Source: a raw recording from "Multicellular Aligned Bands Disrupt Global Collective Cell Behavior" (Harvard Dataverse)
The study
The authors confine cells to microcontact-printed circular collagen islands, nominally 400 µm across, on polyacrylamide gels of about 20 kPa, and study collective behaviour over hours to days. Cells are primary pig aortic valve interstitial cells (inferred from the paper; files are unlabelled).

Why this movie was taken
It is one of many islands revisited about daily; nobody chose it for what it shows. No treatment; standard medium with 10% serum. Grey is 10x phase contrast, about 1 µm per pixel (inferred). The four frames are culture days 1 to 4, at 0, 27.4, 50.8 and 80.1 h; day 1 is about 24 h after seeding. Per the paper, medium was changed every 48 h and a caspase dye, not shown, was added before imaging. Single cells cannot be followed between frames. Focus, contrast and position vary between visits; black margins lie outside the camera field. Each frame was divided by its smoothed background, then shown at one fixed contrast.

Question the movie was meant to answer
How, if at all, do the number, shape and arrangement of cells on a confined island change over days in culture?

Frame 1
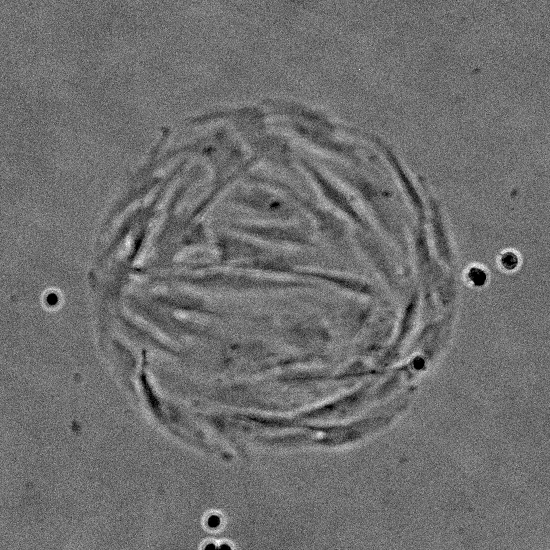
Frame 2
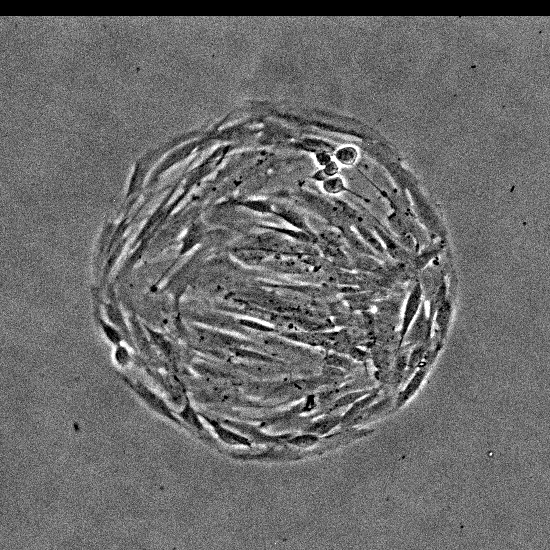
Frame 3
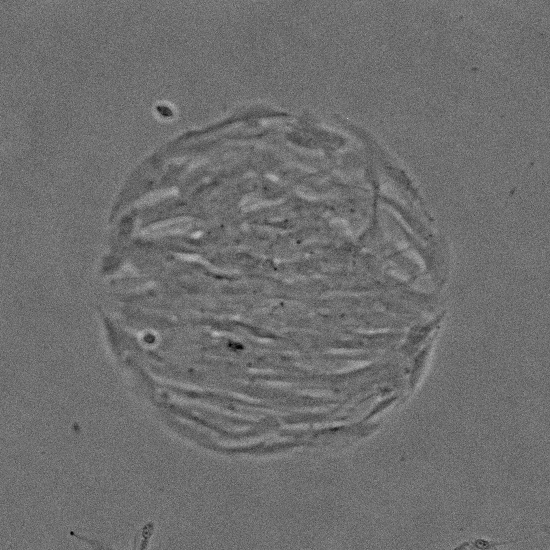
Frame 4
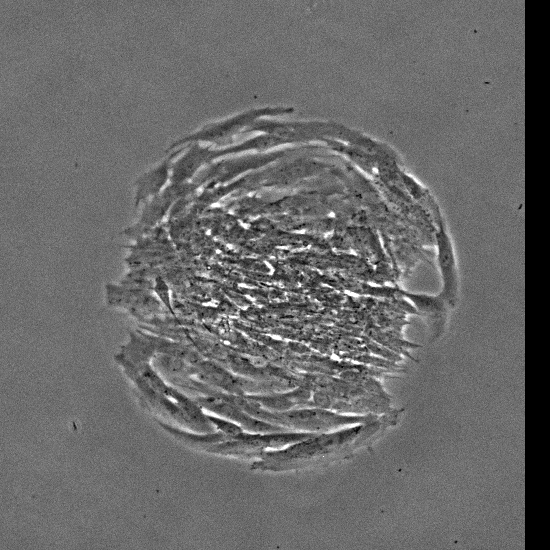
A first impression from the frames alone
The sheet opens close to an earlier point where cells of several orientations converged. Seen: at 27 h core cells, steep edge-following cells and a short oblique strand meet in a star-like node just inside the right rim. At 53 h a few pale, lens-shaped patches lie in roughly the same area, in a low-contrast frame. At 80 h the upper gap occupies about the same place relative to the island centre, by eye within about 10–20 µm. Established: topological defects in aligned cell layers can concentrate stress and are sites of extrusion or hole formation in some cultured monolayers. Inference: the misaligned spot may have marked a mechanically weak place, with the pale patches as thinning before rupture. Cells cannot be followed between visits, so the coincidence could be chance.

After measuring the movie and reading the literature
Cell sheet opens near its alignment-axis ends
On this round island of valve cells, one of five day-4 openings lies where cells pointing in different directions met on day 2, but both lie near an end of the sheet's main alignment axis, so we cannot tell whether the meeting point mattered.

No test here addresses cause: that would need force measurement or images every half hour between 50 and 80 h. The test of position that could be run came out against a role specific to the defect.

By day 4 the valve-cell sheet on this island has five openings along its left and right rim. The first reader noticed that the upper right one lies where cells of several orientations met at 27 h. That is right. Debris on the gel aligns the visits to about half a pixel, the meeting point falls inside the later gap, and a director analysis that recovered planted defects finds a +1/2 defect 18.6 px from its centre. Cropping, drift or display scaling cannot easily have produced this; smoothing can move the computed defect by about 20 px. It is one opening of five; the other four lie 48-89 px from the nearest 27 h defect.

Cells in a small disc are known to form two defects at reproducible positions. On the four islands, 12 of 13 hand-outlined openings and 8 of 10 early +1/2 defects lie within 26 degrees of the axis. Because I outlined the openings knowing the question, I repeated this with an automatic rule for gel-like pixels. It agreed clearly on two islands, partly on a third, and not on the fourth. Axis-end opening is thus well supported for two of four islands.

Are openings closer to defects than to other places near an axis end? Against positions spread over 40 degrees, yes at 27 h (p 0.01-0.03). Within 25 or 15 degrees, no (p 0.08-0.69), and the reverse measure gave p 0.06 and 0.25. Only 4 of 13 openings are within 25 px of a 27 h defect. In favour, one opening on each of three islands overlies or touches an earlier defect.

The pale patches at 53 h are undecided. They are brighter than bare gel, and similar lenses elsewhere stayed covered. Yet the automatic rule finds more gel-like pixels near this island's axis ends at 53 h (6.9% against about 1%), though it misfires on another 53 h frame.

My reading, inferred, is that openings and defects share the axis ends, perhaps because aligned cells pull there. From memory the source paper reports raised traction and detachment at band ends, but it could not be opened. The nearest paper opened models holes driven by defects in epithelial-type sheets. What remains new is one well-registered example in valve cells, without a demonstrated role for the defect.

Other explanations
1. The +1/2 is itself a weak point (about 20%). For: overlap in main; other2's largest opening contains its 27 h +1/2; other3's opening contains its 53 h +1/2; excess over a null spread 40 deg about the axis end (p 0.01-0.03 at 27 h, 0.03-0.14 at 53 h; 0.011-0.046). Against: no significant excess within 25 or 15 deg (27 h p 0.14-0.16; 53 h p 0.08-0.69); the reverse measure, defect to gap, gave p 0.06 at 27 h and 0.25 at 53 h; only 4 of 13 openings within 25 px; main's left 27 h +1/2 has no gap within 65 px; other3's left 53 h +1/2 has none.
2. Coincidence unrelated to alignment (about 10%). For: other4 gives no automatic support; four islands only. Against: clustering in main and other2.
3. Peeling during medium change or handling as the trigger (about 3%, not testable).
4. Registration or focus artefact (about 2%). Against: sub-pixel speck match, gap reads as bare gel.
Separately, the 53 h patches as thinning before rupture: about 20%, undecided for one smooth patch at (422,282).

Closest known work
PMC13469578 (opened at passages): nearest. Model in which pairs of +1/2 defects generate strain that opens holes, citing epithelial experiments on soft substrates. Same: defects precede holes. Differs: epithelial-type extensile simulation, no island rim. Left as new: one registered example in contractile valve cells at a rim, without a shown causal link.
PMC8767198 (opened): says, citing Duclos et al., that cells in a small disc form two defects at reproducible positions. Same geometry; no openings.
PMC10019763 (opened): stationary +1/2 defects in myoblast sheets nucleate bilayers; accumulation, not tearing.
PMC8478414 (opened): fibroblasts on circular patterns align radially at the rim; no tearing in the passages read.
PMC10334361 (source, not openable): band-end traction and detachment, from memory only.

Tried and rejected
First circle fit inflated by smoothing, replaced by hand-set circles. Unconstrained registration failed for other3 and most of other4; redone with rotation limits, still only 2 to 6 specks there. Automatic gap masks missed other4's notches and added false rim patches, so openings were outlined by hand, unblinded. The hand-based angle result (mean 10.7 deg against 45, 0 of 20,000) is therefore overconfident and not relied on alone; a check was run as an automatic check and weakened it. Defect-to-gap distance (p 0.06 and 0.25) is dominated by islands with an unopened end, but is reported as adverse. The 40 deg null result is not taken as evidence for a defect effect because narrower nulls remove it. other4's lower opening is an edge retraction, not a closed gap.

